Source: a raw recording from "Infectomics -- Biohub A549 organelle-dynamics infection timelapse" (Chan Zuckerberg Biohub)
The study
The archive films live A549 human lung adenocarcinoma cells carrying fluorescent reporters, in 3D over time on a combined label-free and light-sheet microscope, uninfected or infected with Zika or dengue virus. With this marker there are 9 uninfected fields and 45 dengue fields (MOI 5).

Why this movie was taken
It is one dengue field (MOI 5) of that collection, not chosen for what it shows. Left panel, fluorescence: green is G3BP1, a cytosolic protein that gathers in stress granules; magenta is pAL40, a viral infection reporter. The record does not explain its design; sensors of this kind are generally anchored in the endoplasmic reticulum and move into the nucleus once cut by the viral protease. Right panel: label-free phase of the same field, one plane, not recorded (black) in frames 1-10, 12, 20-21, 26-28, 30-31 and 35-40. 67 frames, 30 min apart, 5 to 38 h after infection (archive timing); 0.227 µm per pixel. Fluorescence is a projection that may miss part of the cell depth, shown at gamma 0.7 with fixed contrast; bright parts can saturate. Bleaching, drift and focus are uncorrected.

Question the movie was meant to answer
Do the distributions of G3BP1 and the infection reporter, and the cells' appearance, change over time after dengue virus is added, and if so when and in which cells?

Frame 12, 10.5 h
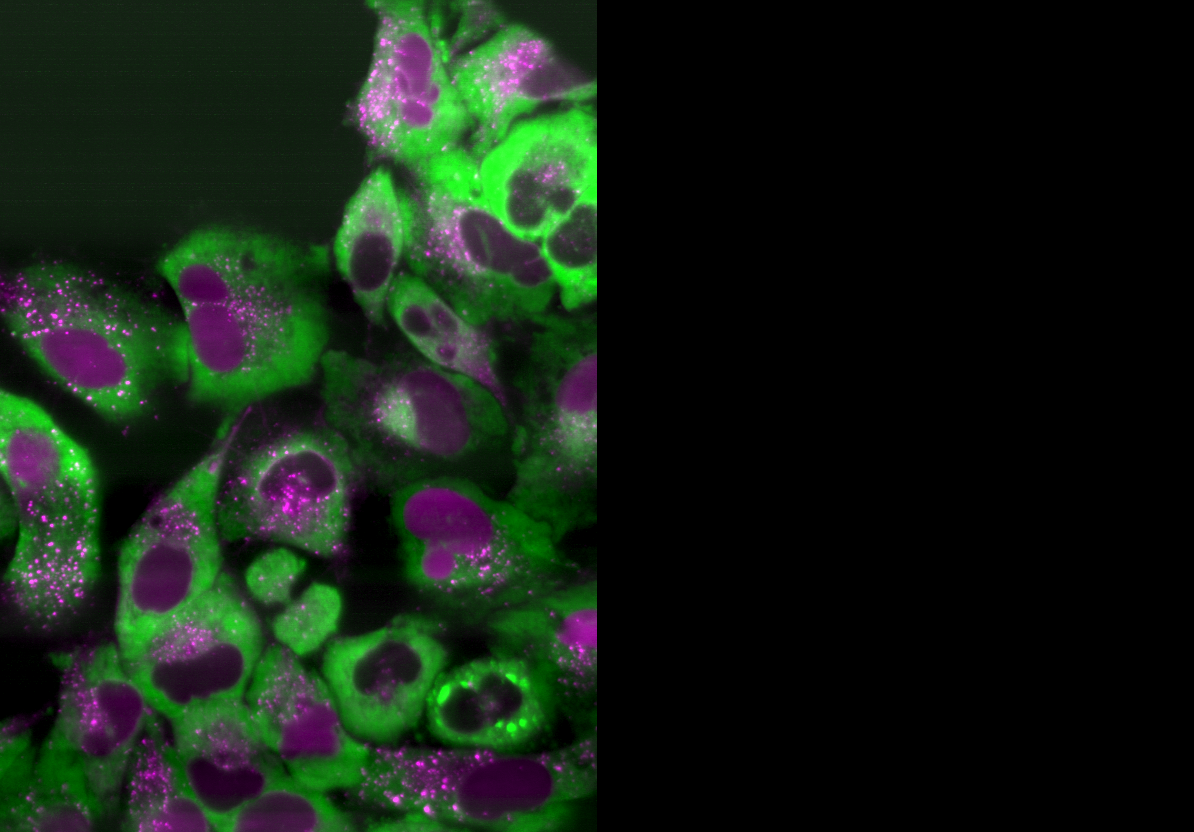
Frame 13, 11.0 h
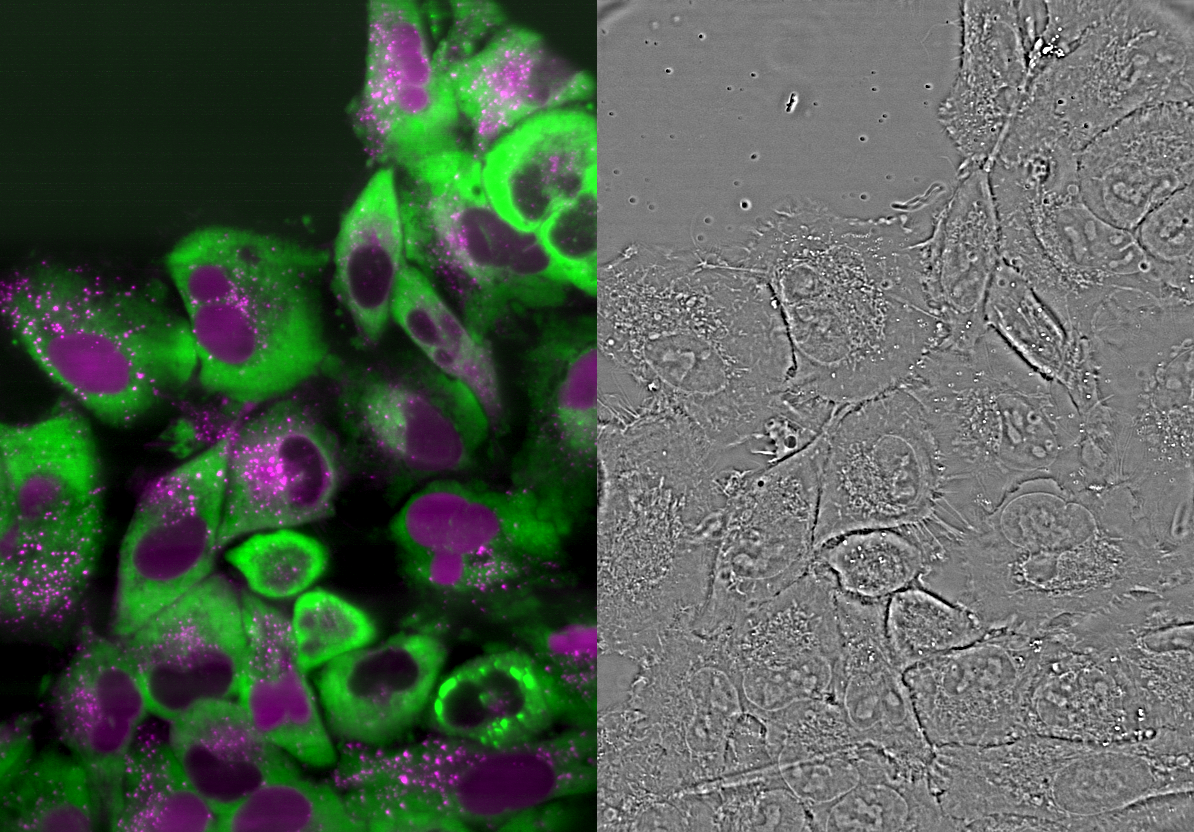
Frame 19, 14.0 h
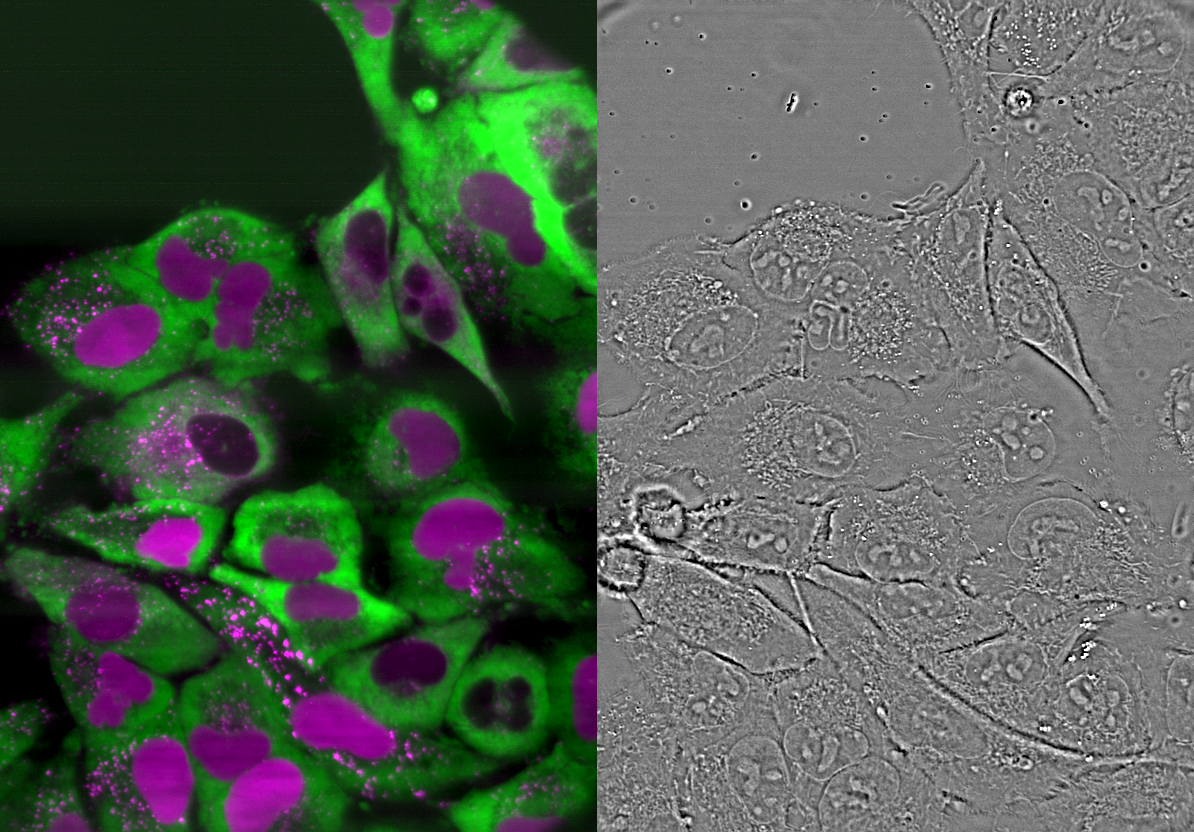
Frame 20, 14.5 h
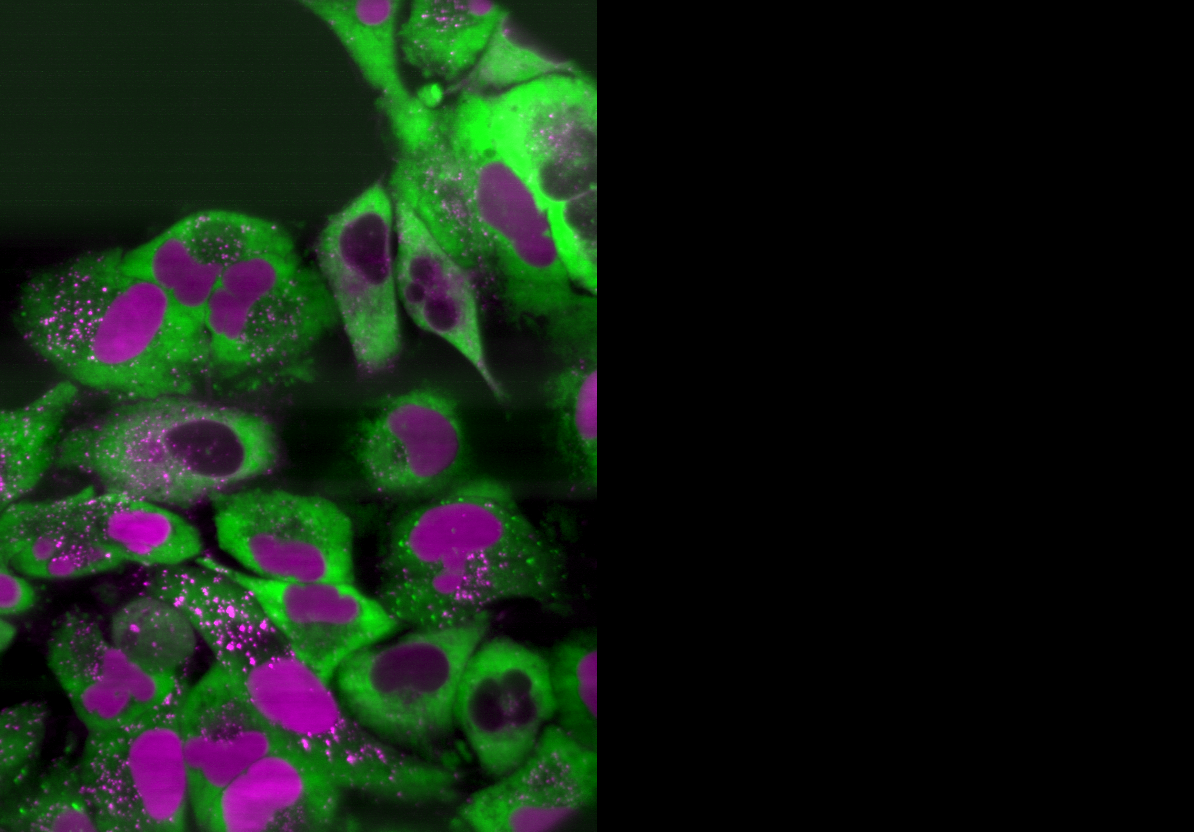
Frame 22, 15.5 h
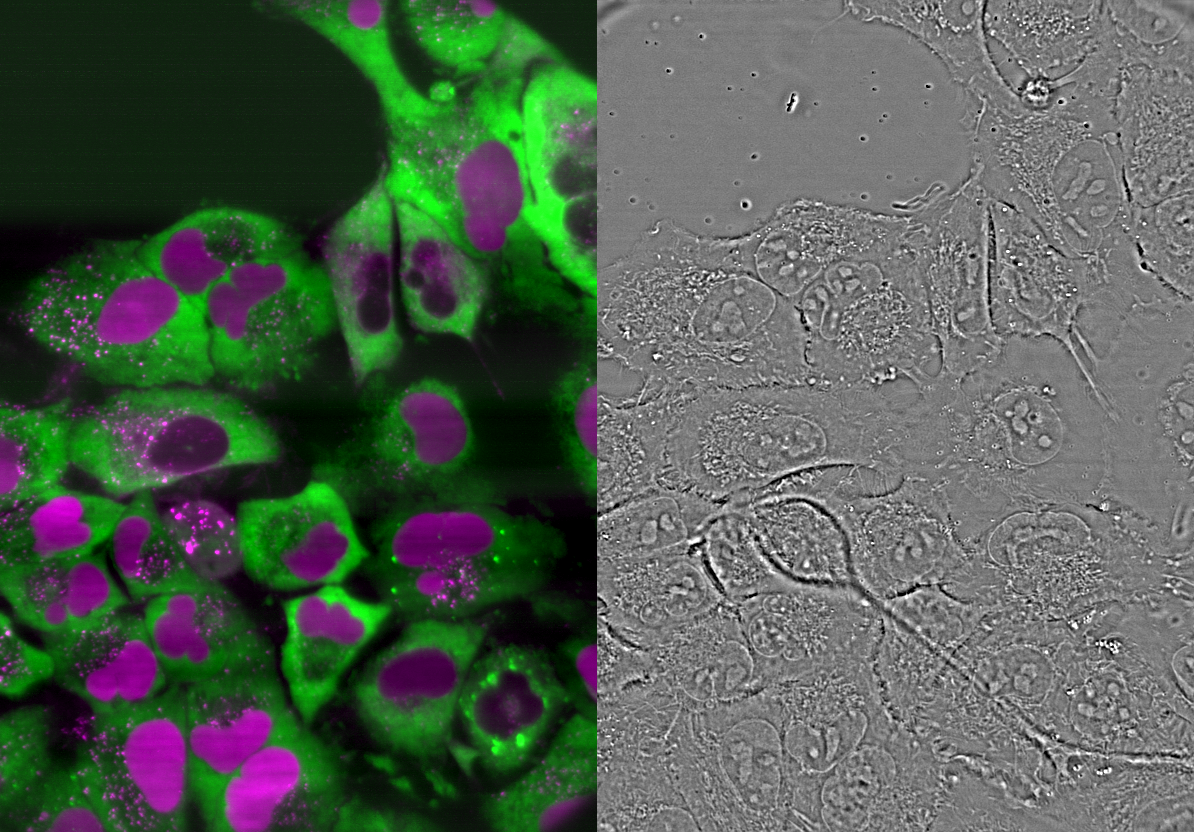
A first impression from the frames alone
Two sisters pass through the same stress sequence, about an hour or two apart. Seen in frames: the notes treat these as unrelated neighbors, but the two daughters born at 10.5 h can be followed side by side to the end. The polygonal daughter makes peripheral granules at about 24 h, gathers G3BP1 against its nucleus at 25-26.5 h, disperses it by 27.5-28.5 h, swells with vacuoles at 29.5-33 h and makes granules again at 34 h. Its sister makes granules at 25 h, gathers G3BP1 near the nucleus at 26.5-27.5 h, shows G3BP1-free vacuole-like spaces at about 29.5-30 h and makes lasting granules from about 31 h. Inference: peripheral granules, perinuclear mass, vacuoles and second granules may be stages of one program whose timing is partly inherited from the mother (viral dose, cell size, stress-kinase level). The program does not fix death: the polygonal cell dies at about 36.5 h and its sister is alive at 38 h.

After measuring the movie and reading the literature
Dengue-exposed sisters share stress stages; inheritance not shown
Two daughters of one cell in a dengue-treated dish both formed stress-protein granules, gathered the protein beside the nucleus, filled with empty-looking bubbles and made granules again, but an unrelated cell showed nearly the same order and only three of six sister pairs stayed roughly in step, so inheritance is not shown.

The test that would decide inheritance, many sister pairs scored blind against touching non-sisters, was not done, and the automatic substitutes were too noisy. What follows is a confirmed observation with an unproven cause.

The first reader was right about the cells. A mother rounds at 10.0 h and is divided at 10.5 h, and both daughters can be followed without a swap. The polygonal daughter makes granules at 24.0 h, gathers G3BP1 beside its nucleus at about 25-27 h, disperses it, has vacuoles from 29.0 h and granules again at 33.5 h. Its sister starts granules at 25.0 h, gathers a lumpier mass at 25.5-27.5 h, has vacuoles from 29.0 h and new granules from 31.0 h. Phase shows the vacuoles separately, starting in the same frame in both. The sister's mass is seen in the images but not in the mass measure, and the projection could make a thicker region look like one. One daughter dies at 36.5 h; the other is alive at 38 h.

The lag is not constant: the sister is an hour late, then level, then 2.5 h early. A single inherited clock would not do this (inference).

Nearly the same order appears in one unrelated B2 cell, whose mass, unlike theirs, outlasts the vacuoles' start. That makes 3 of 13 followed cells, so the course is not shown to be general. It was not seen by eye in one uninfected field, which was not measured. A B2 cell with lasting granules never shows nuclear reporter. Infection as cause is therefore untested.

Of six sister pairs, three agree roughly, one partly and two do not. A second pair in this field, missed by the first reader, gathers and loses a mass and is gone by about 33 h, while the touching non-sister keeps its mass and lives; but it skips the early granule stage. A B2 pair agrees roughly, a B3 pair in onset only. In two B2 pairs granules begin 6.5-7.5 h apart, or last in only one sister. An unrelated neighbour starts half an hour before the polygonal cell, and the sisters' traces rank 33rd of 91. On the other side, only 24% of automatic onset pairs in this field fall within an hour.

Sister similarity in division and death is already documented with a proximity control (PMC6299096). The record has no paper. Only the ordered G3BP1 course is left as possibly new.

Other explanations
1. Sister inheritance of timing or type of response (about 30%). For: P/S. Second pair in this field (tracks 32/66), born at frames 15-16 from a binucleate mother: both gather a mass (33-36 and 36-37), lose most of it with fine granules at 48, and are gone by about 57, while the touching non-sister 36 keeps its mass and lives. B2 pair 40/41: granules about 42 against 40, vacuoles 54 against 48. Partial: B3 pair, mass and granules about 35-37 against granules 40, but one disappears at about 44 and the other lives to at least 53. Against: 2 of 6 pairs out of step; P/S lag reverses; death differs in P/S; pair 32/66 has no clear granule stage before the mass and vacuoles are clear in only one, so it does not run P/S's course; too few pairs.
2. Shared surroundings or contact (about 10%). P and S stay close throughout. Not separable here; track 36 differing from 32/66 in fate speaks against contact alone.
3. Whole-field disturbance at the frame 40-41 jump (about 2%). P, 36 and 17 start before it; could affect S's start.
4. Tracking swap (about 1%). Continuous crops exclude it.
5. Projection or focus (about 1% for the whole course; more for S's mass alone). See observation details.
6. Reporter or imaging stress (about 1% as sole cause by inference). No such course by eye in 1 uninfected field, coarse sampling, not measured. Against infection as cause: one B2 cell with long-lasting granules never shows reporter in its nucleus.

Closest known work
NEAREST, opened: PMC6299096 (passages read). Sister colon cancer cells have correlated division times (rho 0.73, 80 pairs) and death times under cisplatin (about 0.64, 93 pairs), and unrelated cells equally close in space do not. Same: sister similarity, with the control needed here. Differs: drug, no virus, no G3BP1. Left as new: only the ordered G3BP1 course itself, in 3 cells; sister similarity as such is known.
PMC9640912 (passages read): live dengue protease reporter and ER in U2OS; nuclear reporter at about 14 h on average, perinuclear ER signal growing over 20 h. Same: single-cell timing after dengue. Differs: no G3BP1; keyword passages returned nothing on lineage or vacuoles.
Abstract or opening only: PMC6039982, lineage correlations in A549 under a toxin; PMC6418128, synchronous transcription in sisters; PMC8857493, flaviviruses recruit VCP-NPL4 to disassemble stress granules; PMC5066959, rabies virus induces G3BP1 stress granules.
Stress granules switching on and off in virus-infected cells is known to me from memory (hepatitis C work); the searches did not return that paper, so it is a lead only.

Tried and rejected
Automatic search for sister pairs from paired track starts: 7 candidates in five movies, missed most visible divisions, so pairs were read by eye.
Automatic granule onset: agrees for P (39) and 36 (38), but gives 62 for S, probably because S's high early index raises its threshold; it calls an onset by frame 50 in 41 of 67 tracked cells over five movies. Since it misses S, it is not a valid test of the pair. Median difference between onset pairs 1.5-3.5 h by movie; 21-50% within 1 h.
Trace-similarity ranking: kept only as a weak null; no positive control showed that it finds a matching pair. The pair lies at 141 px, outside the 130 px neighbour group.
Lobed nuclei of the second pair are split by the segmentation, so that pair is visual only. B2 division giving tracks 39/45 not followed securely. By-eye onsets were not blinded, and several other-movie onsets are known only to the sampled interval (2-4 frames).
Not run: measurements on the uninfected movie; blind scoring of more pairs; the other dengue fields of the archive, which were not offered.

